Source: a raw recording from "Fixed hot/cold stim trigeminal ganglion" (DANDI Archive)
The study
The authors use two-photon calcium imaging in larval zebrafish while flowing water is warmed and cooled in a fixed sequence. Targets are the trigeminal ganglion, which holds the somatosensory neurons of the head, and, in the study description, the lateral hypothalamus.

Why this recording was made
It is one of several planes from fish 42 (5 days old, nac -/-, Elavl3-H2B:GCaMP6s), each with its own run of the sequence; this is plane index 2, aimed at the trigeminal ganglion. Neighbouring brain and ganglia may be in view; nothing is labelled. Grey is nuclear GCaMP6s in neurons, brighter as calcium rises; the file name's 'vglut' may mean a second label. Single panel, 198 frames, each averaging 13 raw frames (5.4 s), 0-1073 s; brief events are blurred. Field about 167 µm wide (0.434 µm per pixel). Water: about 24 °C at 28 s, 18.6 at 78 s, 25 at 104-114 s, 24 at 136 s, 30.6 at 171 s, 28.6 at 195 s, 33.5 at 226 s, about 31-32 at 259-322 s, 18 at 415-498 s, 25 at 543-624 s, 32 at 661-728 s, 25 at 808 s, 18 at 922-970 s, 28.7 at 1021 s, 25.2 at 1051 s, 31.6 at 1073 s. Motion and bleaching are uncorrected; sideways or depth shifts can mimic activity.

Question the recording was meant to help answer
How do these neurons respond to hot and cold stimuli?

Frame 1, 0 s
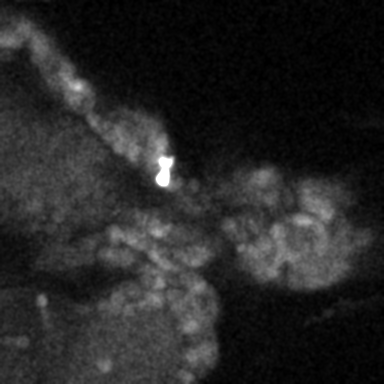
The likely subject is the trigeminal ganglion, the sensory relay for the head. Its neurons send one branch to the skin and another into the hindbrain, so water temperature is detected at skin endings and the spikes reach both the cell body and the brain. In other work, thermally gated channels, including TRP family members, start this process, and different larval neurons respond to warming or cooling. Spiking lets calcium in, and some reaches the nucleus, where H2B-GCaMP6s reports it slowly, over seconds.

The compact cluster of neurons outside the brain, lying lateral to it, is probably the trigeminal ganglion, perhaps with lateral line ganglion cells beside it. The bands and clumps nearer the midline are probably brain neurons bordering dim regions, likely neuropil, which contains few nuclei. Nothing is labelled, so these identities are provisional.

The fixed sequence will test which cells follow warmth, cold or the change itself. At the start most neurons sit at a modest, fairly even brightness, consistent with rest, though one frame cannot separate activity from indicator expression. The saturated pair at the brain margin could be strongly active neurons, unhealthy cells that have lost calcium control, or autofluorescent pigment; only its behaviour over time can tell.

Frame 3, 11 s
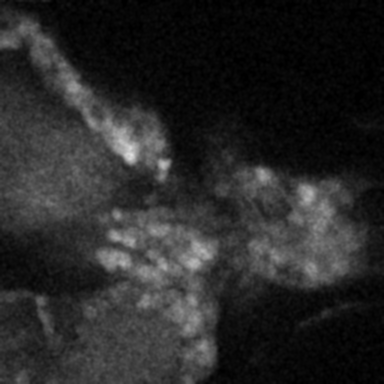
The neurons show no clear thermal response yet. The tissue has most likely moved in depth, so many nuclei in view are not the ones seen at 0 s. In the probable trigeminal ganglion, a ring-like arrangement of cells gives way to a different pattern, while new nuclei sharpen in the neighbouring brain clusters, and near the midline a dot becomes a thin oblique streak, as expected when a slanted structure is cut at another level. Settling of the mounted fish or the start of water flow could cause this.

The very bright pair at the brain margin is still saturated at 5 s and only moderately bright by 11 s. That pace fits calcium clearing after a burst, since nuclear GCaMP6s usually decays over several seconds. The depth shift probably adds to the loss, because the whole field changes together, so the two causes cannot be cleanly separated here. A permanently bright pigment becomes less likely, though its leaving the plane is not excluded. The brighter neurons at the end of the adjacent brain band and in the medial clusters could be active or newly in focus; resting brightness should be judged once the plane settles.

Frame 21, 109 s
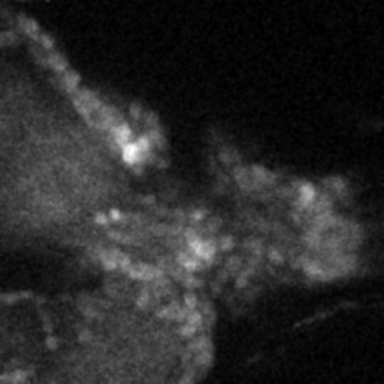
Cold-responsive neurons in the probable trigeminal ganglion fire in turn as the water cools from about 24 to 18.6 °C. The first acts almost at onset: near the lateral end of the anterior edge, a nucleus flares to near saturation at 33 s, after less than 1 °C of cooling, and is almost back to rest by 44 s. Another edge neuron brightens from 38 s, and by 71-76 s four nuclei are bright, some saturated. A brief early responder followed by others in deeper cold would fit cold-gated channels in skin endings with different thresholds, or cells sensitive to falling temperature. Most of the ganglion stays even, so this is a sparse subset. Most of these cells dim soon after rewarming begins; one stays saturated to 87 s and loses its signal by 98 s, at about 23.5 °C.

The tissue keeps shifting in depth rather than settling. However, the 11, 76 and 93 s views resemble one another closely, and between them these nuclei rise and fall while their neighbours barely change, so calcium is the better explanation. One brain-band neuron is also bright around 71-82 s, and a nucleus at the brain margin around 82-93 s, perhaps downstream responses. One cooling episode cannot separate cold itself from falling temperature or flow.

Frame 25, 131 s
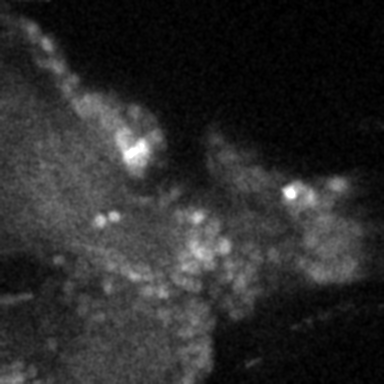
One neuron at the edge of the probable trigeminal ganglion abruptly becomes active as the water slips from 25.3 °C at 114 s to 24.0 °C at 136 s. Its nucleus does not stand out at 120 s, is near saturation at 125 s and is still bright at 131 s. A second nucleus toward the lateral tip brightens more modestly by 131 s, while most of the ganglion stays even.

A burst of spikes could raise nuclear calcium this fast. The plane is still drifting, as new nuclei sharpening in the adjacent brain show, so a bright cell may instead have come into focus. The sudden, isolated jump favours calcium, but not decisively.

The neuron lies where one of the earlier cold responders was and is probably the same cell. If so, it last fired near 19-22 °C and now fires near 24.7 °C, so absolute cold cannot explain this; the slight fall in temperature would, and touch, flow or spontaneous activity still could. The bright end of the brain band changes gradually with the drift, so I would not call it a response.

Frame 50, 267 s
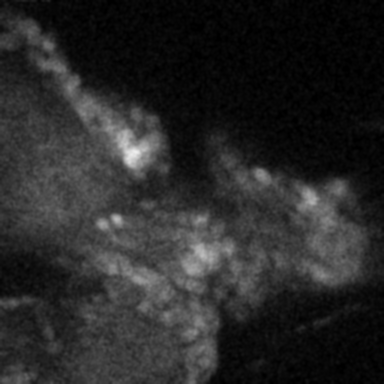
Neurons in the rounded posterior part of the probable ganglion fire in brief, synchronous bursts once the water is warm. The part is even through 169 s, although the water is already about 30.5 °C. Four or five nuclei are bright at 174 s, still bright at 180 s, and have lost nearly all the extra signal by 185 s. Two or three flash again at 218 s, near 33 °C, and keep only about a fifth of that rise at 223 s. The brain changes little between 180 and 185 s, so calcium explains this better than drift. These cells lie apart from the edge neurons active during cooling.

Heat-gated channels at skin endings could drive them, with rapid adaptation. However, the first burst comes after warming has levelled off, and the cells switch on and off together within one 5.4 s frame, which suggests a shared trigger such as a struggle or touch in the warm. In larvae the trigeminal ganglion lies close to the anterior lateral line ganglion (PMC10423815), so this rounded part could even hold flow-sensing neurons.

One posterior brain neuron rises over 169-180 s and fades by about 202 s, a possible downstream or movement-related response. The edge neuron saturated at 131 s is dim by 153 s, consistent with a transient burst. The nucleus brightening farther medially at 267 s may simply have entered focus.

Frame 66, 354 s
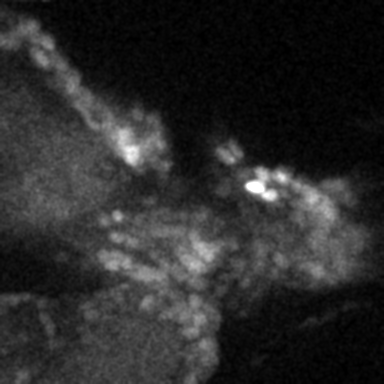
A group of probable trigeminal neurons along the ganglion's anterior edge becomes strongly active by 354 s as the water cools from 31.2 °C at 322 s through about 27 °C. None of these nuclei is strongly bright at 338 s; by 354 s one is saturated, a neighbour is nearly so, and several nearby are moderately bright. They lie in the region that responded to the first cooling, supporting a cold-responsive subset. The water is still warmer than at the start of the recording, so they are signalling falling temperature rather than absolute cold.

The plane drifts slowly in depth during this cooling, so the paired nuclei at the medial tip may partly have come into focus; the saturated one appears in a single step without a matching jump in the tissue and is harder to explain that way.

During the warm hold the posterior group flashes once more: two of its nuclei brighten at 272 s, at a steady 31.7 °C, and are back to rest at 278 s. A brief burst without warming suggests a trigger other than rising temperature, perhaps movement. One edge neuron also brightens briefly at 283-289 s. The medial nucleus I attributed to refocusing at 267 s stays at much the same brightness to 310 s, consistent with a cell held in focus.

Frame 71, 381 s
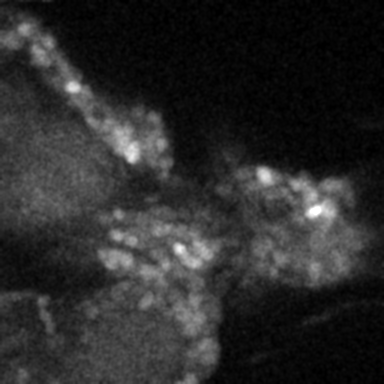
Activity in the probable trigeminal ganglion passes from one set of edge neurons to another as the water cools from about 27 to 23 °C. The neuron saturated at 354 s is still bright at 359 s but close to its neighbours by 365 s. A farther lateral neuron starts to brighten around 365-370 s, near 25 °C, and is saturated by 376-381 s, while one on the anterior margin stays bright. This order would fit cold-sensitive neurons with different thresholds, some firing briefly at the onset of cooling and others once it is colder.

Drift limits this reading: the paired nuclei at the medial tip blur away by 365 s, so the first neuron's dimming may be partly loss of focus. The lateral neuron's steady rise beside still-visible neighbours is better evidence for calcium.

In the brain, one band neuron brightens gradually to 381 s, possibly a downstream response. A neuron in the cluster beside the ganglion is bright at 359-365 s, dim at 370-376 s and bright again at 381 s. The tissue drifts only slowly and in one direction over these frames, so repeated bursts explain this better than focus shifts.

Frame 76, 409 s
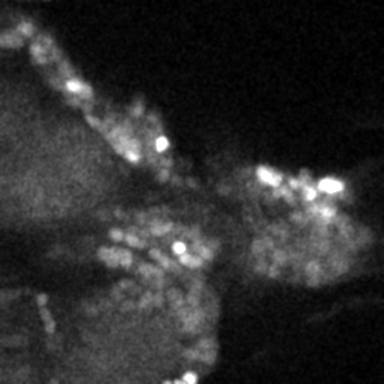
The cold-responsive group in the probable trigeminal ganglion is recruiting more neurons as the water cools from about 23 to 19 °C. The neuron saturated at 381 s peaks around 387 s and by 398 s has dimmed, though not to rest, while one farther lateral on the anterior edge starts at 387 s and stays saturated from 398 s. That lateral neuron lies where a nucleus flared at 33 s, early in the first cooling, so it is probably the same cell responding again near 22-23 °C. The anterior-margin neuron, already active, strengthens through 409 s, joined by an adjacent nucleus and a smaller one between the two bright sites. Nearby cells hold their pattern, so calcium explains this better than drift. It supports the staggered order suggested earlier: some neurons probably signal falling temperature and adapt, others fire on as cold deepens. The rounded posterior part stays even.

In the brain, a neuron at the lateral edge of the band turns on from 387 s and is saturated by 398 s, possibly relaying cold input. The cluster neuron beside the ganglion brightens again by 409 s. Nuclei brightening at the field's edge may partly be moving into view.

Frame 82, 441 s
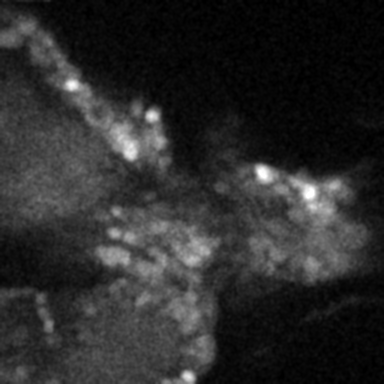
Most of the cold-responsive neurons in the probable trigeminal ganglion quieten while the water is held at 18 °C, as expected if they adapt or mainly signal falling temperature. The saturated lateral neuron stays strong to 419 s, then drops close to its neighbours by 430 s. The anterior-margin neuron weakens but is still bright at 441 s, so it may carry a more sustained cold signal. A neuron between these two, already moderately active, fires again, jumping to near saturation at 441 s after changing little at 436 s. Repeated bursts during steady cold could explain this, though touch or spontaneous firing could too. The rounded posterior part stays quiet.

In the brain, the neurons at the band's lateral edge and in the adjacent cluster fade over about 10-15 s from 414 s, as slow clearance of nuclear calcium would produce. Their parallel decline fits a shared cold-driven input, but does not prove one. Another band-edge neuron brightens from 430 s; slight drift makes that less certain.

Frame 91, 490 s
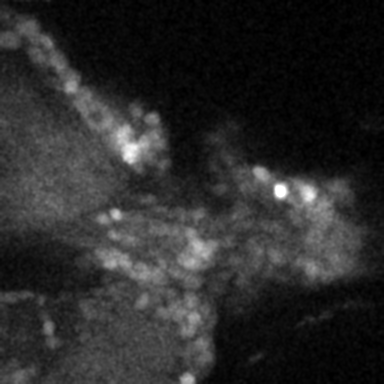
A further neuron in the probable trigeminal ganglion becomes strongly active although the water has been at 18 °C since 415 s. It lies on the anterior edge between two earlier responders, is only faint at 441-447 s, brightens by 458 s and is saturated by 479-490 s. The slow build-up suggests sustained firing that loads the nucleus with calcium. Neither falling temperature nor a brief touch explains it easily; delayed cooling of deeper tissue, a slow cold-driven process or spontaneous firing could. The neuron that jumped at 441 s declines from 447 s but remains moderately bright, the anterior-margin neuron fades, and a lateral one rises briefly around 458 s. Prolonged cold is therefore accompanied by shifting activity among a few edge neurons, not uniform adaptation, while the rounded posterior part stays quiet.

In the brain, one band neuron fades gradually. The band-edge neuron dims by 458 s, brightens around 474-479 s and dims again by 490 s, suggesting repeated bursts, though drift, evident among the medial nuclei, may contribute.

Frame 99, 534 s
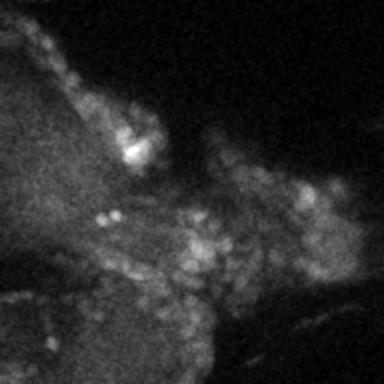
The cold-responsive edge neurons of the probable trigeminal ganglion fall silent, probably as the water rewarms from 18 °C at 498 s toward the 25 °C recorded at 543 s, which would remove the drive on cold-gated channels in the skin. The most active neuron dips at 496-507 s, is saturated again at 512-517 s, then is indistinct by 528 s. A small neuron beside it brightens only at 507-512 s, so firing in this group was still fluctuating late in the cold or early in rewarming. The anterior-margin neuron fades more gradually, and the lateral one dims but remains visible.

The abrupt loss is not clean evidence of firing offset: nuclear GCaMP6s usually clears slowly, and between 517 and 528 s the plane shifts, with different nuclei sharpening between ganglion and brain. Both probably contribute. The rounded posterior part shows no clear recruitment, so its earlier warm-responsive neurons may need warmer water than this. The brighter end of the brain band changes with the drift and is not a secure response.

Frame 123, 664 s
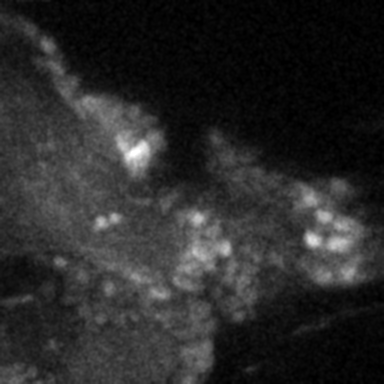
Neurons of the rounded posterior part of the probable ganglion switch on together as the water reaches about 32 °C. They are even through 654 s, begin to brighten at 659 s, when the water is 31.6 °C, and by 664 s four or five nuclei are strongly bright and two nearer the posterior margin are weaker. This repeats the synchronous bursts at 174 and 218 s in the same region, separate from the anterior-edge cold responders, which show no matching recruitment.

The group stayed quiet while the water warmed from 18 to 25 °C, held there, and then rose to nearly 31 °C, so rising temperature alone is not enough. Heat-gated channels could impose a need for warmer water, but the abrupt joint onset would also fit a movement or touch that is more likely in the warm.

The plane does shift between 643 and 664 s, but similar views at 556 and 577 s lack these bright nuclei, so calcium is the better explanation.

During the steady 25 °C hold one anterior-edge neuron flares at 566 s, with no change in the water, and a brain nucleus brightens at the same time; both suggest spontaneous or touch-driven firing. The persistently brighter lateral edge neuron changes little through holding and warming, suggesting high baseline rather than a thermal response. The brain shows no secure warm response.

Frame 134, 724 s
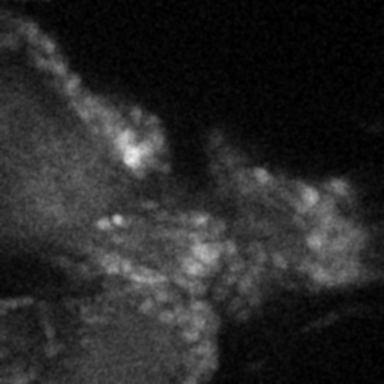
The synchronous burst in the rounded posterior part of the probable ganglion ends abruptly although the water stays at 31.9 °C. The group is still strongly bright at 675 s and has lost about nine tenths of its extra signal at 681 s. It then flickers back weakly at 686 and again at 697 s before settling to rest. The neighbouring cell cluster keeps its pattern, so loss of focus is unlikely.

The neurons therefore do not report steady warmth. Desensitising heat-gated channels or declining excitability could end a response like this, but a smooth adaptation would not by itself produce the joint stop within one 5.4 s frame and the joint rebounds. Those look more like a shared, episodic drive, such as bouts of movement felt by mechanosensory neurons, or bursts imposed on cells that warmth has made more excitable. So quick a loss also shows that nuclear GCaMP6s clears within a frame in warm tissue.

An anterior-edge nucleus brightens gradually from about 697 to 724 s, but brain nuclei also sharpen as the plane drifts, so I would not call either a thermal response.

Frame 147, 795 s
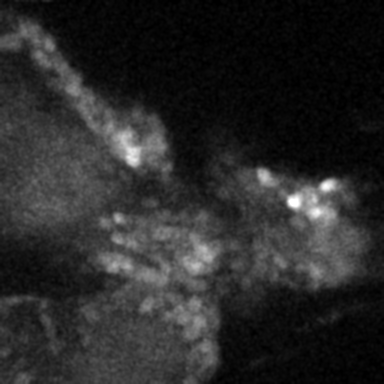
Several cold-responsive neurons on the anterior edge of the probable trigeminal ganglion switch on together as the water cools from 30.1 °C at 761 s to about 26.5 °C. None stands out strongly at 784 s, two begin to brighten at 790 s, and by 795 s two are saturated or nearly so, with two or three bright neighbours. The group fell silent when 25 °C was reached by warming from 18 °C, so these neurons are signalling falling temperature rather than absolute cold. This strengthens the interpretation of the 354 s response, and cold-gated channels that reset their threshold during warmth could explain it. At least three of the bright nuclei lie where neurons fired in the earlier coolings, so the same cells are probably responding again.

The plane drifts slowly through this cooling, changing the medial nuclei, so some of these cells may be better in focus; their sudden brightness, clustering and the lack of a jump in the surrounding tissue favour calcium. A more medial edge neuron brightens slowly over the preceding minute or more, which fits the drift at least as well as an early response. The rounded posterior part stays quiet. A nucleus beside the brain band, at the site of the bright pair seen at 0 s, flares at 763 s and fades by 773 s, without a clear thermal link.

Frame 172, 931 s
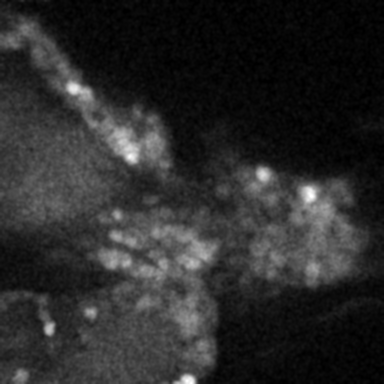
The cold-responsive edge neurons of the probable trigeminal ganglion respond in two rounds. The group active at 795 s largely fades by 817 s, after the water reaches 25 °C, as expected if it signals falling temperature and adapts. The second round begins as the water slips through 24 °C and continues toward the 18 °C recorded at 922 s. One edge neuron fires briefly at 855-861 s, the lateral-most at 866-871 s and its neighbour nearer the posterior part at 877 s. Another brightens by 888 s, saturates at 899-910 s and is weaker but still bright at 931 s, and a medial one joins around 910-920 s. The lateral-most cell and its neighbour also fired in the previous coolings, so individual neurons respond repeatedly, the first of them near 24 °C. The sequence again fits staggered thresholds, while the rounded posterior part stays quiet.

A pair of neurons beside the brain band is saturated at 833-861 s, then near baseline at 888 s while surrounding tissue looks similar, so calcium explains it better than drift. It lies clearly apart from the bright pair seen at 0 s and is a different pair.

Near 18 °C, several posterior brain nuclei brighten by 910 s and one band neuron by 931 s. These may be downstream cold responses, though drift and lack of labels leave this open.

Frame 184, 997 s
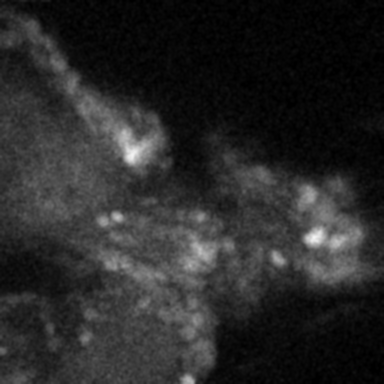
The probable trigeminal ganglion switches from cold-edge activity to a burst in its rounded posterior part as the water rewarms quickly, from 18 °C at 970 s to about 26 °C. During the cold hold, the lateral edge neuron peaks near 942 s and then declines, consistent with adaptation, while its more medial neighbour stays bright to about 975 s, a more sustained cold signal.

By 997 s the medial neuron is indistinct, and one strongly bright nucleus, bright neighbours beside it and a separate, more medial one have appeared, none prominent at 991 s. They lie where the earlier warm-period bursts occurred. The plane shifts too, so some may have entered focus, but their brightness favours calcium. The water is then several degrees cooler than at the 174, 218 and 659 s onsets but is rising at about 0.4 °C per second, the fastest warming so far. A rate-sensitive warm response could explain the early start; a movement provoked by the rapid change could too.

In the posterior brain, one neuron flares at 942 s and fades by 964 s during steady cold, possibly spontaneously; the active band neuron weakens gradually. The pair beside the brain band that was saturated near 850 s brightens again, more weakly, at 964-980 s.

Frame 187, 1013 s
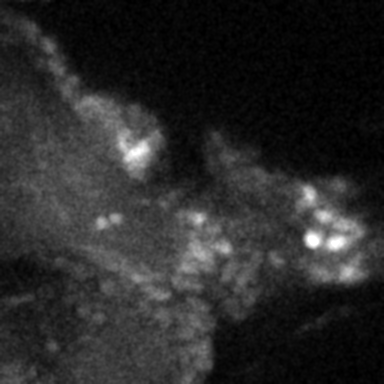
The posterior group in the probable trigeminal ganglion bursts again, and more strongly, as the water approaches 28.7 °C. At 997-1002 s one nucleus dominates its moderately bright neighbours, and it dims at 1008 s. By 1013 s it and the nucleus lateral to it are saturated, while three or four others brighten toward the anterior, lateral and posterior margins.

The plane shifts between 1002 and 1008 s, so that dimming may be loss of focus. The neighbouring cluster looks much the same at 1008 and 1013 s, however, so the joint rise is better explained by calcium. Every warm period so far has recruited this part of the ganglion, which links it to warmth. Heat-gated channels opening at skin endings would do this, but by 1013 s warming has almost stopped, so the peak again fails to follow either temperature or its rise closely. A shared trigger such as movement remains possible.

The separate medial nucleus I included at 997 s fades during the shift and is only faint at 1013 s, so it is not a secure warm responder. The brain shows no matching response.

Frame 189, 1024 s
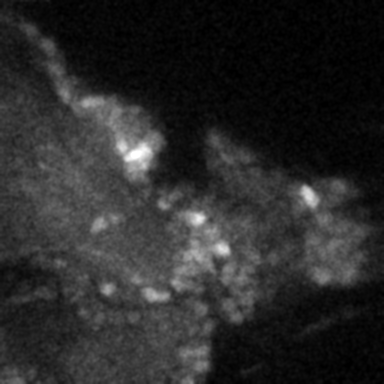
The posterior burst in the probable trigeminal ganglion ends at once, with the water holding near 28.7 °C. The two saturated nuclei keep only about a sixth of their extra signal at 1019 s and blend into the even posterior part by 1024 s. The tissue does shift in this step and brain nuclei sharpen, but the same neurons were clearly visible in a closely similar view at 180 s, so loss of focus is not the main reason. The single-frame drop repeats the stops at 185 and 681 s. These neurons therefore fire in discrete bursts that end together, rather than fading gradually at a steady temperature. Rapid adaptation could do this, and so could the end of a movement or another shared drive.

One anterior-edge neuron dims at 1019 s and is strongly bright by 1024 s. It could be an early cold responder, since the water has begun falling toward the 25.2 °C recorded at 1051 s, but drift leaves this open. The two nuclei brightening in the neighbouring cluster and those in the brain band may simply be sharpening.

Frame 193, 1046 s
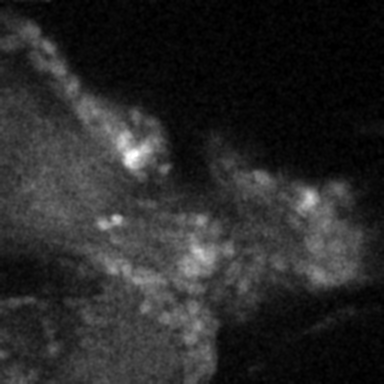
The probable trigeminal ganglion responds only sparsely as the water probably cools from 28.7 °C at 1021 s toward 25.2 °C at 1051 s. The anterior-edge neuron is still strongly bright at 1029 s and weakens by 1035-1040 s. The neighbouring cluster changes little from 1029 to 1035 s, so at least the start of this fade probably reflects calcium clearing after a brief burst. That fits an early cold responder that adapts, although a spontaneous burst is also possible. The group recruitment seen at 795 s is absent through 1040 s, perhaps because this cooling is smaller or starts from less warmth. The posterior warm responders stay quiet.

By 1046 s the tissue has shifted sharply in depth, rearranging brain, cluster and ganglion together. The bright edge nucleus and the more medial one now visible could therefore be renewed cold responses or different cells entering focus. The two cluster nuclei hold fairly steady to 1040 s and are lost with the shift, so they give no evidence of a thermal response.

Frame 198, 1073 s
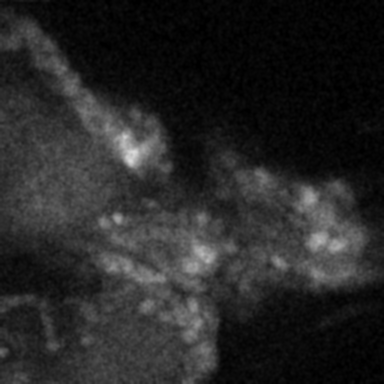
Activity in the probable trigeminal ganglion passes from an anterior-edge neuron to the posterior group as the water turns from cooling to warming. The edge neuron brightens from 1046 s to near saturation at 1051 s, when the water reads 25.2 °C, in nearly the same view. That makes a cold-driven burst likelier than the refocusing I left open at 1046 s. It drops by 1057 s and stays only moderately bright, as expected if rewarming removes the drive.

The rounded posterior part is even through 1068 s, but by 1073 s, at 31.6 °C, two adjacent nuclei are bright. The tissue shifts slightly, but the brain keeps much the same pattern, so calcium explains this better. Each of the four strong warmings has now been accompanied by activity here, which supports a link with warmth and a group separate from the cold-responsive edge. Fewer cells respond than at 174 or 664 s, perhaps because the recording ends early in recruitment. A separate nucleus medial to them also brightens modestly; it did so with the group at 997 s too, so it may belong with it, though refocusing is possible. The brain shows no matching response.

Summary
The probable trigeminal ganglion converts water temperature into spikes. Skin endings detect the change, probably through thermally gated channels, and each active neuron's calcium reaches its nucleus, where H2B-GCaMP6s reports it. Most neurons stayed even while small subsets responded.

Anterior-edge neurons fired in turn during cooling to 18.6 °C, the first at 33 s and others to about 93 s. They fired again in a staggered order from 354 s, at about 27 °C, into the 18 °C hold, with changing members active until about 517 s. They responded again at 795 s, 855-931 s and 1051 s. Several positions lit up in more than one cooling.

Neurons in the rounded posterior part fired together in brief bursts, all in warm water: 174-180, 218, 272, 659-675, 997-1013 and 1073 s. Three of these bursts collapsed within one 5.4 s frame at nearly steady temperature, and one began at a steady 31.7 °C. They may not be simple warm sensors.

Some brain neurons brightened during cold (398 and 931 s), perhaps downstream. One posterior brain neuron rose at 174-180 s, but it did not do so again at 664 s. Imaging depth drifted with water temperature, so warm and cold views contain partly different cells.

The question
Partly answered. Cooling recruits sparse anterior-edge neurons (33-93, 354-517, 795 and 855-931 s). Some fire within 1 °C of the onset of cooling, others deep in the cold, and activity fluctuates at a steady 18 °C. Cold-period firing at the anterior edge was also seen in the other recordings examined, from this fish and two more.

The hot response is less clear. In this fish every posterior burst came at 26 °C or above, and other planes of this fish and fish 45 burst mostly in the warm. In fish 80, however, a similar posterior group burst in the same synchronous way at about 25 °C (120-125, 583-588 and 844-850 s) and during cooling (343 s). The bursts are therefore not specific to warmth. In three of the recordings, burst frames also differed slightly more from their neighbours, which fits small movements but does not prove them. Warmth may drive these cells directly, make them more excitable, or simply make the fish move more.

Exact thresholds are not shown, because the plane drifts and nothing is labelled. Edge bursts at 125-131 s, in slight cooling, and at 566 s, in steady 25 °C water, show that not all edge firing follows strong cooling.

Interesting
1. Cold-responsive cells and synchronously bursting cells lie apart. The posterior group could be warm-sensing or touch-sensing trigeminal neurons, or part of the anterior lateral line ganglion, which lies close by (PMC10423815). That study also saw strong spontaneous calcium transients in trigeminal neurons. I am fairly confident of the separation and unsure of the cause. Recording tail movements at each temperature, in paralysed and unparalysed fish with ganglion-specific labels, would decide it.

2. The edge group fired at 354 and 795 s while the water was still near 27 °C, yet was mostly quiet near 25 °C after warming from 18 °C (534-643 s). Cold neurons may reset their set point after warmth, or simply follow falling temperature. Confidence is moderate, since depth drifts with temperature. Ramps to 25 °C from several starting temperatures and at several speeds, with depth correction, would separate these.

3. Different edge neurons fired in turn during steady 18 °C (441-517 s). This could share out a prolonged cold signal, or be spontaneous. Confidence is moderate to low. Repeated long holds at 18 and 25 °C, with tracked cells and cold-channel blockers, would show whether cold drives it.

